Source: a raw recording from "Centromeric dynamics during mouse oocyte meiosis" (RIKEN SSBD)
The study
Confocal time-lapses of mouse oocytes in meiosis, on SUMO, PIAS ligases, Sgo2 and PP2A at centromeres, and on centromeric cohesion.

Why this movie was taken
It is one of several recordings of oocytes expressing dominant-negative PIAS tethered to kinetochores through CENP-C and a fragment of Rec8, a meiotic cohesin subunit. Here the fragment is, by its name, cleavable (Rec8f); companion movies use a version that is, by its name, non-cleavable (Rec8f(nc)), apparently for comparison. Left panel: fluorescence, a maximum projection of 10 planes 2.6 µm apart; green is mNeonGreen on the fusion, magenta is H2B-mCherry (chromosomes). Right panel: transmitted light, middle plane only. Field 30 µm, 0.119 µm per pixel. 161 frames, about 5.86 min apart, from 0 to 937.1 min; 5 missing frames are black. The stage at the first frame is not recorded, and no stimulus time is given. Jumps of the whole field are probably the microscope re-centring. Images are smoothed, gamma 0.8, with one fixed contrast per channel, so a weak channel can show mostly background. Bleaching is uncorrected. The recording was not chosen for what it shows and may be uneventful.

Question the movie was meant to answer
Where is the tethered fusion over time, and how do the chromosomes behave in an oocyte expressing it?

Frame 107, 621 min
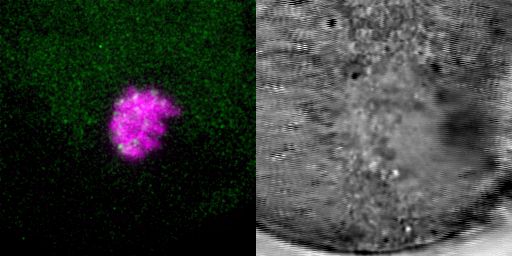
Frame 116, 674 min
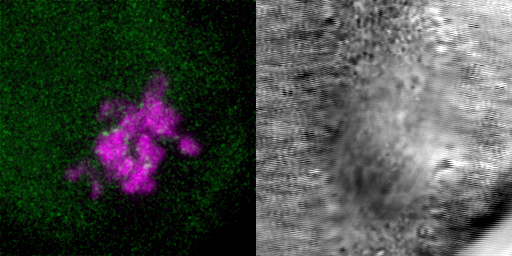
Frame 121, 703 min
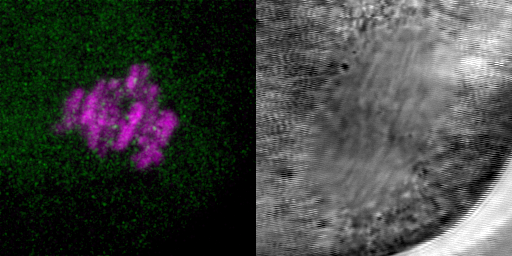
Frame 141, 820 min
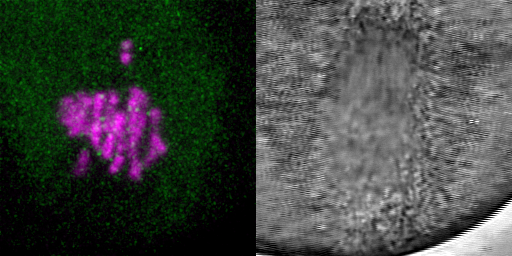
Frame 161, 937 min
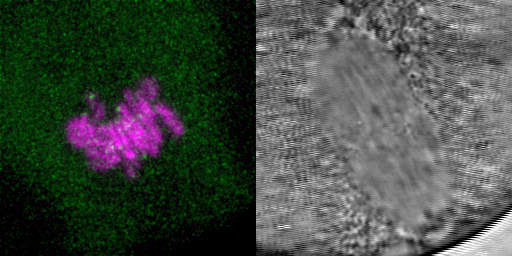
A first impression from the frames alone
Small chromosome bodies leave the meiosis II band toward both poles and are taken back, for almost four hours, without anaphase. Seen: narrow bodies stand apart at 720, 802, 820, 826, 855 and 908 min, up to about 10 µm out, yet the band is never depleted in step and is still ragged at 937 min. From the notes: the outliers hold about 2-5% of the set's H2B, against 5% for an average dyad. Established: a chromatid without its sister cannot hold a stable bipolar attachment. Inference: some sisters have lost centromeric cohesion and shuttle between poles, perhaps because protection failed at anaphase I. Small dyads with faulty kinetochores remain possible. The fusion cannot be blamed, because companion oocytes do not separate cleanly by construct.

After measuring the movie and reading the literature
Half-sized chromosomes wander and return in one egg
In this one mouse egg, waiting in meiosis II, thin chromosome rods of about half the normal size repeatedly stray from the central band towards either pole and the strays later clear, probably because some sister chromatids have already come apart; one of four companions that could be followed clearly shows the same.

What cannot be settled first: these are projected movies with no second kinetochore marker, no spreads and no untethered oocyte. That the strays are single chromatids is inferred, and their cause is untested.

After the first division, this oocyte builds a meiosis II spindle and stays arrested on it, as an unfertilised egg should. Its chromosomes do not settle. From frames 114-120 onward, thin rods stand apart from the band. Between frames 122 and 161 a poleward body is present in 26 of 40 frames, on both sides at once in ten. Fifteen one-sided episodes occur and all end before the last frame, though bodies could not be followed individually. The observation is confirmed, but it begins earlier than reported, and the lack of anaphase is normal.

Straying alone is not abnormal: companions L28 and L53 have strays in 24 and 11 of 57 frames. What differs is size. L47's strays hold 3.0% of the H2B, while its own meiosis I bivalents read 5.6% by the same method, close to the expected 5%. L28's strays hold 5.1% and L53's 4.8%. The L47 value holds at three thresholds; L53 drops to 4.1% at one. L47's strays are mostly slim rods. Some are dyad-sized, with 10 of 42 above 3.7%, so a mixture of pairs and singles is likely. Body counts and green-spot direction did not help.

Of four testable companions, one clearly shows half-sized strays: L18, the only non-cleavable oocyte that could be followed (2.4%). L44 is ambiguous, and L28 and L53 are clean. So the reader is right that construct does not sort these oocytes: L47 is nominally cleavable. But the reader's firm "cannot be blamed" goes too far; with one non-cleavable oocyte, the tether is neither convicted nor cleared. Green signal after anaphase in L47 matches clean L28 (0.51 each), and later green in L18 is no higher than in cleavable oocytes, which argues against a simple explanation by leftover fusion.

The best account is that cohesion failed in some sister pairs at the meiosis I-II transition, and the freed chromatids wander on the spindle. The reader placed the failure at anaphase I; anything from then to prometaphase II is possible. Projection cannot create the bodies; focus could trim their share, but not obviously by half.

The behaviour is in print: scattered chromatids in eggs with partly degraded Rec8 return in about 62% of cases (PMC9858517), and REC8 degradation reproduces the scattering. The likely source, Ding et al. 2018, was not readable; it is cited for SUMO and PIAS maintaining pericentromeric cohesin after anaphase I. What remains is one more oocyte with a known phenotype, and a mild question about why a cleavable tether did not protect it.

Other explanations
- Intact small dyads with faulty kinetochores (about 10%). For: small mouse dyads should hold about 2.3% of the set (inference from chromosome sizes), and some strays are dyad-sized. Against: the median is 0.54 of this oocyte's bivalents, several are at 1.4-2%, and they are slim rods.
- Ordinary slow congression of dyads (about 4%). For: L28 and L53 also have strays (24 and 11 of 57 frames). Against: theirs are dyad-sized, and L47's persist about 6 h after anaphase I.
- Failed or parthenogenetic anaphase II (about 1%). Against: the band is never halved and the spindle stays bipolar in transmitted light.
- Segmentation, focus or projection artefact (under 1% for the strays themselves). Focus loss could shave a stray's share, but same-movie bivalents read 5.6%, not low.
- More fusion left in L47 than in clean oocytes: not supported by a coarse test. Green spots 4-14 frames after anaphase I, relative to meiosis I: L47 0.51, L28 0.51, L53 0.41, L44 0.75, L18 0.75. Against any simple link to the tether, in later meiosis II the non-cleavable L18 (0.24-0.34) is no higher than cleavable oocytes (0.28-0.61), and L47 is 0.30-0.39. Bleaching uncorrected, near noise.
- Session or light damage: not excluded. L47 and L18 share the date 160628, but so does L53, which does not show it.

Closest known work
- PMC9858517 (passages read), nearest. Same: in metaphase II-arrested mouse eggs with partly degraded Rec8, single chromatids scatter on the spindle and about 62% realign within 3 h (about 31% without F-actin). Different: cohesin removed by Trim-Away, not SUMO/PIAS. Left as new: only that it occurs in one oocyte with a nominally cleavable PIAS(dn) tether, and the unread source figure may already score it.
- PMC12618256 (passages read): live scattering of single chromatids after REC8 degradation. Different trigger.
- PMC12436617 (passages read): cites Ding 2018; single sisters when separase is not inhibited at the meiosis I-II transition. Same window, other cause.
- PMC5612927 (passages read): single sisters in metaphase II after Mps1 inhibition, by spreads.
- PMC8629431 (passages read): conversion to single chromatids when centromeric REC8 is cleaved.
- PMC9656630 (searched for SUMO and telophase): the only passage returned does not discuss SUMO.
- Ding et al. 2018: not available, not opened.

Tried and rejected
- Counting bodies to tell 20 dyads from 40 chromatids: failed. Maxima at most 18 in L47, 21 in L28, 23 in L44, 27 in L53, and 39 in L18 in a frame that may include the polar body.
- Green spots as evidence of pole-led movement: inconclusive, 5 pole-facing and 9 equator-facing of 18.
- Residual green as the reason for L47: not supported; late green does not separate the constructs either.
- Stray frequency as the diagnostic: rejected. L28 and L53 also have strays (24 and 11 of 57 frames).
- Statistics: p of about 1e-16 for L47 against L28 treats repeated detections as independent, one oocyte each; not used as evidence. Per-frame medians give the same picture (3.2% against 4.9%).
- Polar body in the L18 measure: frames 128 on give 2.4%, so the result stands.
- L44: 2.2% at two thresholds but 3.9% at the third, bodies mostly near the band; left ambiguous.
- L23 leaves the field at about frame 73. L12 and 160701 mut L23 not opened (limit of five).

